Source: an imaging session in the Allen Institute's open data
# A few degrees of gaze change which cells answer a familiar picture in mouse visual cortex

Two neurons in this patch of visual cortex prefer the same photograph. The first answered 81% of its flashes while the mouse sat still and 30% while it ran. The second answered 16% at rest and 98% during running. It looks as though locomotion switches one cell off and the other on. But when this mouse ran, its eye also moved about three degrees to one side. The first cell, apparently silenced by running, still answered 11 of 14 running flashes when the eye stayed within 1° of its usual position, and none of 24 when it had moved more than 3° to that side. The second depended on both gaze and running.

The pattern extends beyond these two cells. Pictures that the animal knew well were each carried by a handful of neurons, and for most pictures a small shift of gaze changed which ones. The same patch held a second, less expected signal. Nearly a third of its picture responses came only after the picture had vanished, and these grew with repetition while the ordinary responses shrank.

## The circuit and the experiment

Excitatory neurons in layer 2/3 of primary visual cortex (V1) combine input from layer 4 and the thalamus with input from their neighbours, and send the result to higher visual areas. Each looks at a small region of the retinal image, its receptive field. Local inhibitory cells keep their firing low, and arousal adjusts their gain.

The recording follows 151 of these cells, 175 µm below the surface, in one 110-day-old male mouse. The cells made the calcium indicator GCaMP6f and were imaged 31 times a second. A brief rise in fluorescence, called a transient here, probably marks a burst of spikes; most single spikes will have been missed. A cell "answers" a flash when it produces a transient within 450 ms.

The mouse had been trained to lick when a repeating picture changed, and had seen the same eight pictures in 11 earlier sessions. On this day it watched passively, without reward. For an hour, pictures appeared for 250 ms, separated by 500 ms of grey. There were 4,622 flashes, 354 changes of picture and 174 omitted flashes. Five minutes of grey screen came before and after, and the session ended with ten showings of a 30-second film.

The mouse was head-fixed on a disc and ran for 17% of the hour, with its pupil about 40% wider than at rest. Its eye made 159 saccades, or rapid jumps, with a median size of 4.6°. Eye angles assume a standard eye size and camera scale, so they are approximate.

## 1. Two cells answer a typical flash

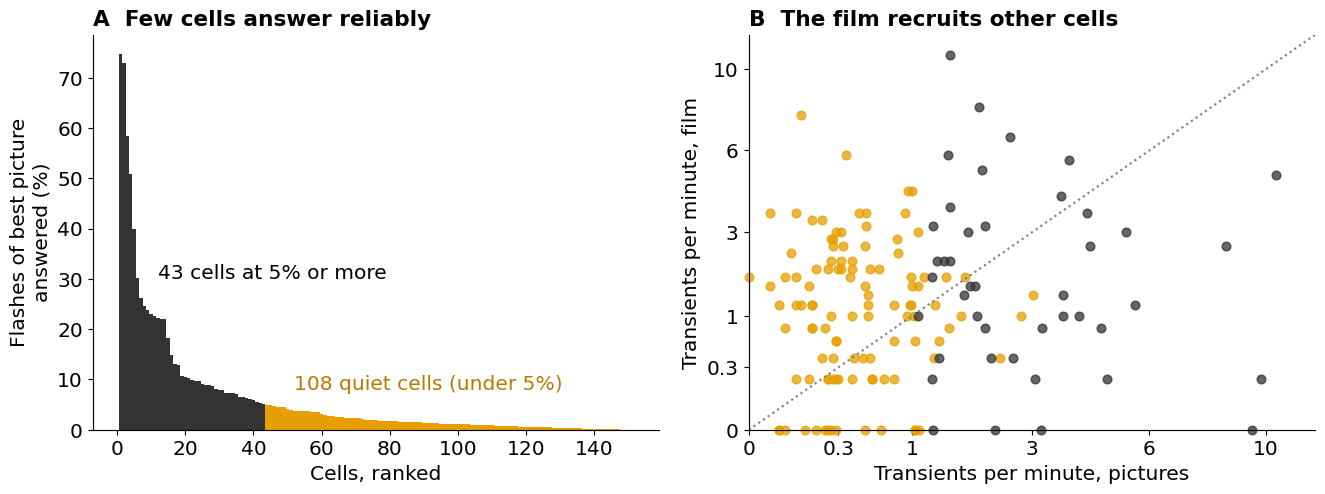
An average flash drew transients from 2.0 of the 151 cells, against about 0.7 when the flash was omitted, and 22% of flashes drew none. The median cell produced 0.65 transients a minute. The typical transient raised fluorescence by 28% and fell by half in 0.2 s. The largest tenth exceeded 90% and made up a third of the summed amplitude. Eleven cells supplied half of all the activity in the hour.

Picture preferences were common, exceeding chance in 93 cells, but they were seldom dependable. Only 43 cells answered at least 5% of the flashes of their best picture, and only four answered more than half (panel A).

Many of the other 108 cells responded when given something else to see. Their mean rate was 0.56 transients a minute during the pictures and about 0.8 on grey. During the film it rose to 1.46, and it stayed there through the last three showings, when the mouse did not run. Twenty-six of them each fired at a fixed moment of the film in at least five of ten showings, where chance predicts fewer than one such cell. A cell's activity during the pictures said almost nothing about its activity during the film (panel B; rank correlation 0.10, against 0.72 between two successive five-minute periods of pictures).

Sparse responses to natural images are well established in mouse V1 (Yoshida and Ohki 2020, PMC7018721). The probable cause is narrow selectivity combined with a high threshold for bursting: eight pictures contain the right feature for few cells, and a moving film offers many more chances. Familiarity may have thinned the responses further, but no new pictures were shown for comparison.

## 2. Small eye movements hand a picture from cell to cell

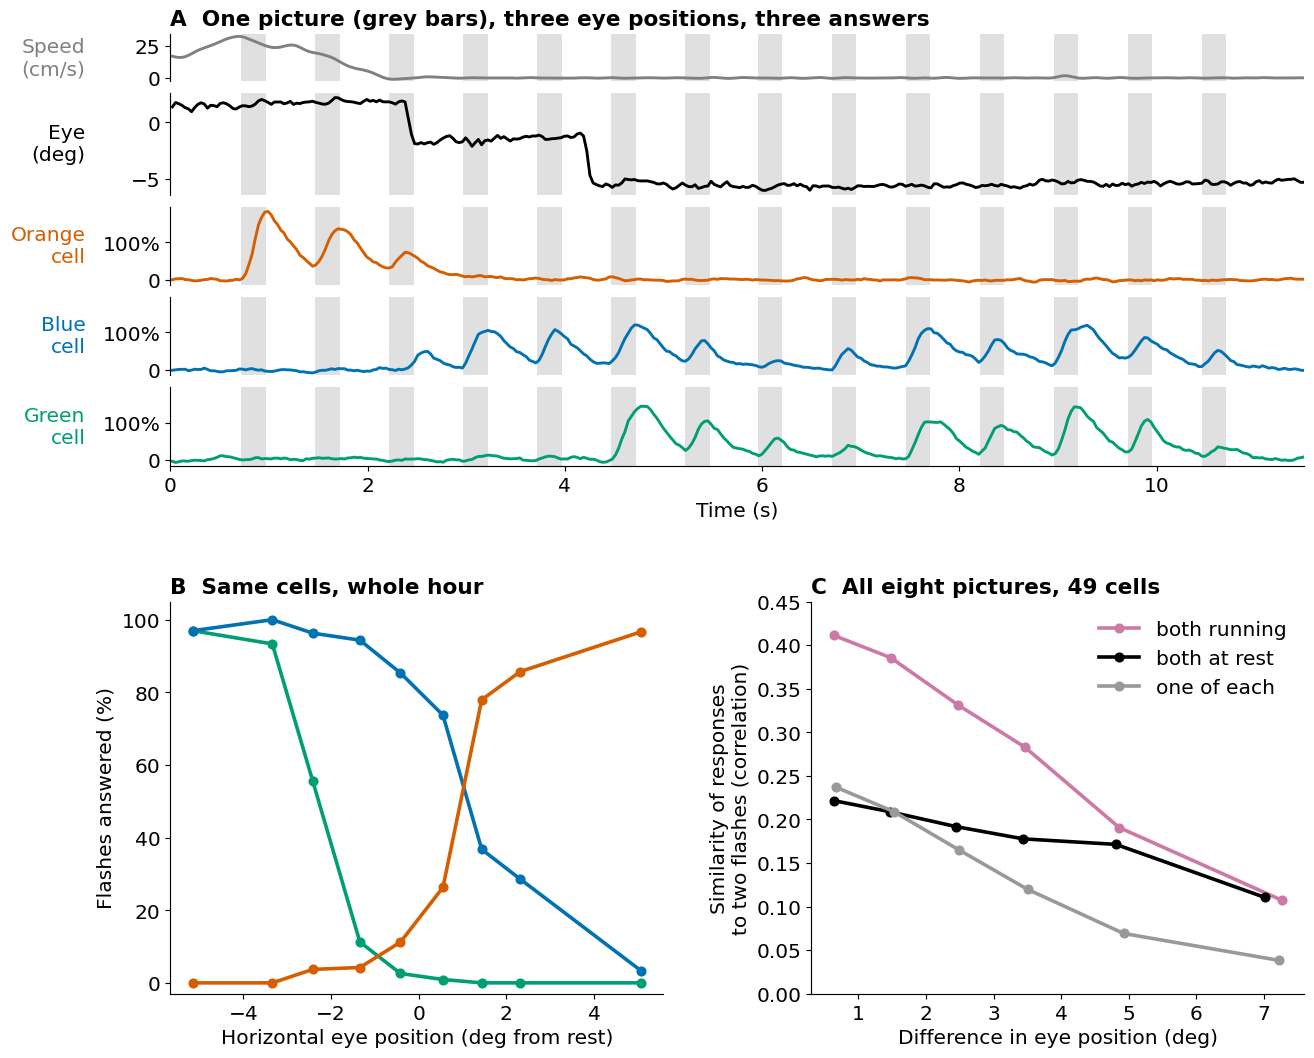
Panel A shows the clearest case, with fluorescence given as a percentage rise. One picture flashes throughout while the eye makes two small jumps. At the first position the orange cell answers. After the first jump, which comes just as the mouse stops running, the blue cell takes over. After the second, made at rest, the green cell joins it. Blue and orange are the first and second cells of the opening paragraph.

These preferences held over the whole hour (panel B), and they did not need running. In the resting mouse the green cell answered 45 of 47 flashes when the eye was more than 3° to one side of its usual position, and 2 of 239 when the eye was on the other side. It went from nearly silent to nearly certain across about two degrees.

The 33 most dependable responses to picture onset, each one cell answering one picture, give the wider view. Eye position predicted on average 16% of their flash-to-flash variance in held-out data, with a median of 10% and a maximum of 70%. It added 11 percentage points to what running, pupil size and elapsed time could predict. Running and pupil size added only 2 points to eye position and time. The contribution of the eye exceeded chance in 22 of the 33 responses.

The population pattern changed accordingly (panel C). Taking rest and running together, two flashes of the same picture evoked patterns that correlated at 0.23 when the eye positions were within 1° of each other, and at 0.07 when they were more than 6° apart. Different pictures gave zero. The change was immediate: across 92 saccades made while a picture was repeating, the similarity of successive responses fell from 0.38 to 0.18.

The effect has limits. It was weaker at rest, when the eye moved less: gaze then predicted 8% of the variance, and the fall across the 28 resting saccades was statistically marginal. Only five of the eight pictures had a response in which gaze predicted over a fifth of the variance, and the most dependable cell of all showed little dependence on it. Eye, running, pupil and time together left three quarters of the variance unexplained.

The likely mechanism is that the eye slides an edge or a patch of texture onto or off a receptive field, and the burst threshold turns this graded change of input into something like a switch. A general eye-position signal sent from elsewhere in the brain fits less well, because the effect depended on the picture. The cells revealed horizontal eye position fairly well for a given picture (correlation 0.60), but a rule learned from the other seven pictures reached only about 0.3. Receptive fields were not mapped, so this remains an inference.

## 3. Running boosts a few cells, and the eye explains part of the reshuffling

Running made onset responses 1.6 times larger in total, in line with the familiar boost in V1. But the rise was far from uniform. Five of the 55 onset responses supplied the whole net increase, and the boost fell from 1.9 times in the first half hour to 1.1 in the second. Sixteen responses more than doubled during running and 26 fell by more than half, against about 5 and 14 expected by chance. The responses were identified mostly from resting flashes, which favours falls.

Part of that turnover went with the eye. During running it sat a median 2.8° to one side of its resting position and made saccades two to three times as often. A response's gaze preference at rest partly predicted how it changed with running (rank correlation 0.5). A resting flash and a running flash of the same picture evoked patterns that correlated at only 0.13. With eye positions matched to within 1°, this rose to 0.24. Two resting flashes at matched gaze gave 0.22 and two running flashes 0.41, so a pattern unchanged by running would have given about 0.30.

A real effect of running remained. With the eye near its usual position, onset responses were still 1.5 times larger in total (95% interval 1.3 to 2.0), again owing to a few cells. The orange cell needed both factors for its full response: with the eye 1° to 2° towards its preferred side, it brightened by 16% at rest and by 102% during running.

Locomotion therefore seems to act in two ways here. It strongly amplifies some cells, probably through neuromodulators and local interneurons, although the details of that circuit are disputed (Pakan et al. 2016, PMC5030095). It also comes with a shift of the image on the retina. Behavioural state is known to contribute to apparent changes in visual representations (Sadeh and Clopath 2022, PMC9481246), and in this mouse gaze was one route by which it did so.

## 4. Nearly a third of the responses follow the picture's disappearance

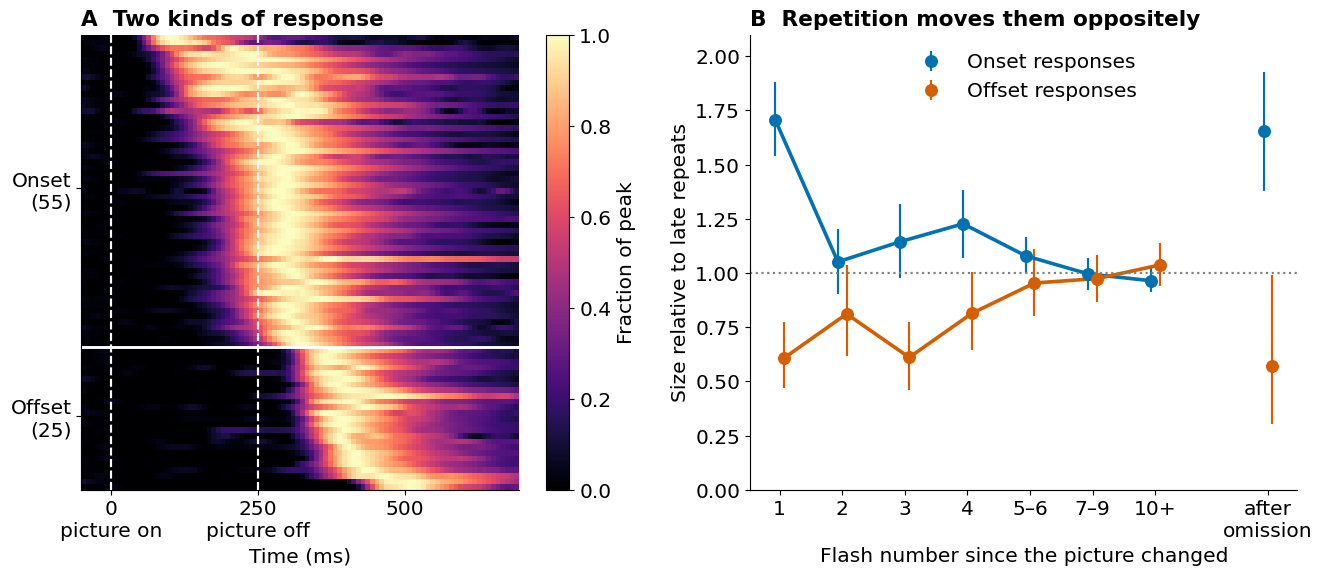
Eighty responses, in 66 cells, were specific to a picture and occurred on at least 2% of its flashes. They fell into two groups (panel A, one row per response). Fifty-five rose while the picture was on, reaching half their peak after a median of 190 ms, with the fastest at about 65 ms. The other 25, in 24 cells, stayed flat during the picture and rose sharply once it had gone. Their timing was tight: the median was 90 ms after the picture ended, and four fifths fell between 75 and 130 ms. They were the less dependable group, supplying just under a fifth of the transients.

These offset responses were not anticipation of the next flash. They occurred on 7% of flashes of the right picture, but on none of 544 opportunities when that flash was omitted. They were also not confined to a separate class of cell. Seven cells answered the onset of one picture and the offset of a different one. Pictures differed in their mix, with one drawing 14 onset responses and no offset response, and another drawing eight of each.

Offset responses may favour quiet states. They halved during running, even with the eye near its usual position. This is probably an overestimate, because they were identified mostly from resting flashes, and across all cells the fall was smaller or absent, depending on the measure. Within rest, a wider pupil went with offset responses 20% smaller and unchanged onset responses.

A plausible mechanism is that the return to grey is itself a stimulus. Where the picture was dark the screen brightens, and where it was light the screen dims, so the retina signals something like the picture's negative. A cell suited to that negative would fire at offset. Rebound from picture-specific inhibition would look much the same. Flash duration never varied, so a response with a long, fixed delay from onset cannot be strictly excluded.

## 5. Repetition weakens onset responses and strengthens offset responses

In the resting mouse, onset responses to a newly changed picture were 1.7 times their size on late repeats, meaning the fifth flash onward (panel B; 95% interval 1.5 to 1.9). Most of this advantage was gone by the second flash.

Offset responses did the reverse. They began at 0.6 of their late size (0.5 to 0.8) and took about five flashes, or three seconds, to build up. Nineteen of the 25 were smaller on the first flash. The contrast held in both halves of the hour, and also among all 151 cells taken without selection, where a change brought 47% more onset transients and 41% fewer offset transients.

One omitted flash reset the onset responses, and perhaps the offset responses too. When the same picture returned after 1.25 s of grey, onset responses were back at 1.7. Offset responses were at 0.6, but too uncertain to exclude no change. For onset responses, a short pause thus did as much as a new picture. This favours picture-specific adaptation that recovers in about a second, such as depression of the input synapses, over a dedicated signal for change. Surprise cannot be ruled out, since an omission is also unexpected.

One guess would unite the two effects. Adaptation to a picture leaves a negative afterimage, which would oppose the picture while it is on and add to its negative when it ends. Their different speeds, one flash against about five, suggest that a single process is not the whole story.

The omission itself evoked almost nothing. At rest, cells produced 0.7 transients a minute during omissions and 0.9 on a steady grey screen. One cell was an exception, firing in 10 of 34 omissions during running, against 4% of ordinary running flashes. This near silence contrasts with inhibitory VIP cells, which are known to ramp up during omissions of familiar pictures (Garrett et al. 2020, PMC7043888).

## 6. Small, scattered groups succeed and fail together

Most pairs of cells fluctuated almost independently. Once the glow of the surrounding axons and dendrites was discounted, which may also remove some real shared activity, their mean correlation from flash to flash was about 0.01. Activity still clustered: six or more cells answered together on 4.4% of flashes, against 1.8% expected from independent cells.

Strong coupling appeared among cells that shared a picture. Of 70 such pairs, 15 correlated above 0.3, with a mean of 0.51, forming groups of two to four cells. The same pairs correlated at only about 0.1 during other pictures, when they were seldom active. Partners lay up to about 370 µm apart, and distance did not predict coupling, so light spilling between neighbours is not the cause.

Another seven pairs were negatively correlated (mean −0.25), as if they inhibited each other. The eye accounted for this completely: they preferred different gaze positions, and allowing for that left a correlation of 0.01. The positive coupling survived the same allowance (0.45), and stayed near 0.4 after allowing for running, pupil size and slow drift as well. It persisted even in the changes from one flash to the next while mouse and eye were both still (0.44).

These groups probably share a fluctuating input or excite one another. Excitatory cells with similar responses are known to connect preferentially (Ding et al. 2023, PMC10054929), but correlations cannot separate the two possibilities.

## 7. Ten cells carry much of the picture, and gaze shifts degrade a fixed readout

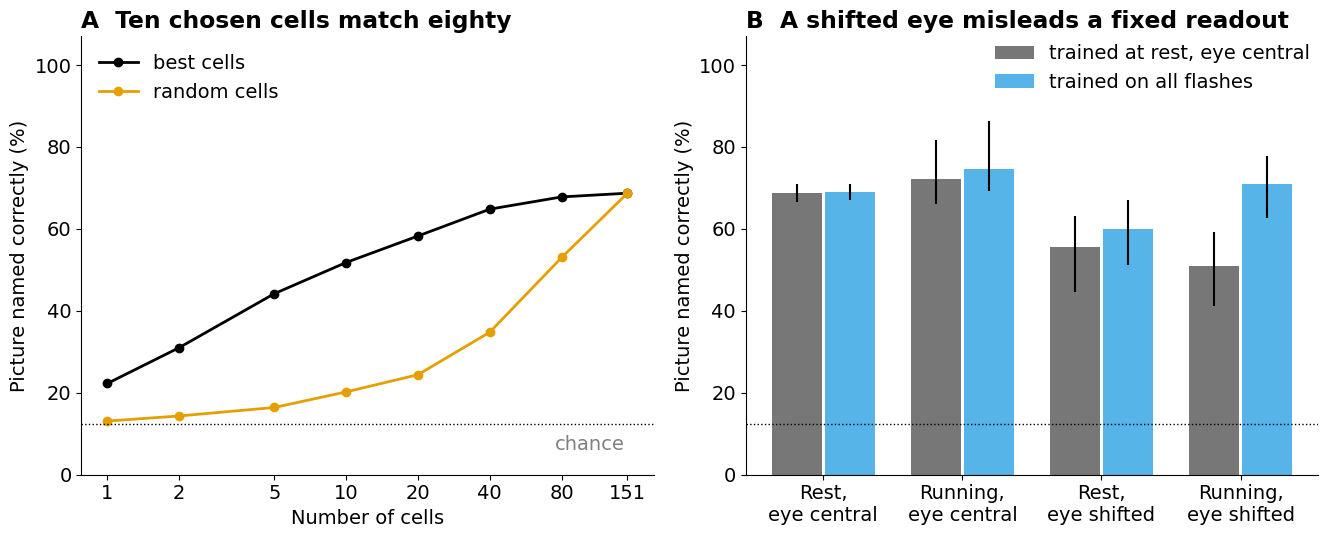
A simple weighted sum of the cells' transients named the picture on 69% of held-out single flashes, where chance is 12.5%. The best ten cells reached 52%, about as much as 80 cells drawn at random, and the best twenty reached 58% (panel A). Pooling up to eight successive flashes raised the full population to about 90%. Transients in the offset period alone gave 27%, so the cortex still carried some of the picture's identity just after it had gone.

The same cells distinguished running from rest fairly well (0.81, on a scale where 0.5 is chance and 1 is perfect). They distinguished a changed picture from a repeat only weakly (0.64). In this passive animal they said more about what was on the screen than about whether it was new.

A readout trained only at rest, with the eye within 1.5° of its usual position, scored 69% under those conditions (panel B, pictures weighted equally). It held up during running if the eye stayed central (72%). With the eye more than 3° away it fell to 56% at rest and 51% during running, still four times chance. During running the information had been rearranged rather than lost, since a readout trained on all flashes recovered 71% on those same flashes. At rest it recovered less (60%). Downstream neurons might gain tolerance to gaze in a similar way, by pooling cells that see one picture at different positions.

## How far this reaches

These results come from one plane in one mouse, and the strongest effects rest on a few dozen cells. Running and gaze varied together, so the cases that separate them are relatively few. The tissue also drifted, by about 20 µm sideways and probably a little in depth. Sixty cells changed their rate more than twofold between the first and last twenty minutes. One coupled group of four faded at least tenfold, and it included two of the five cells most boosted by running. Focus, behaviour and habituation could each have contributed, so these slow changes are not evidence of plasticity. Drift cannot explain the handover between cells at a saccade or the opposite courses of onset and offset responses, which both unfold within seconds.

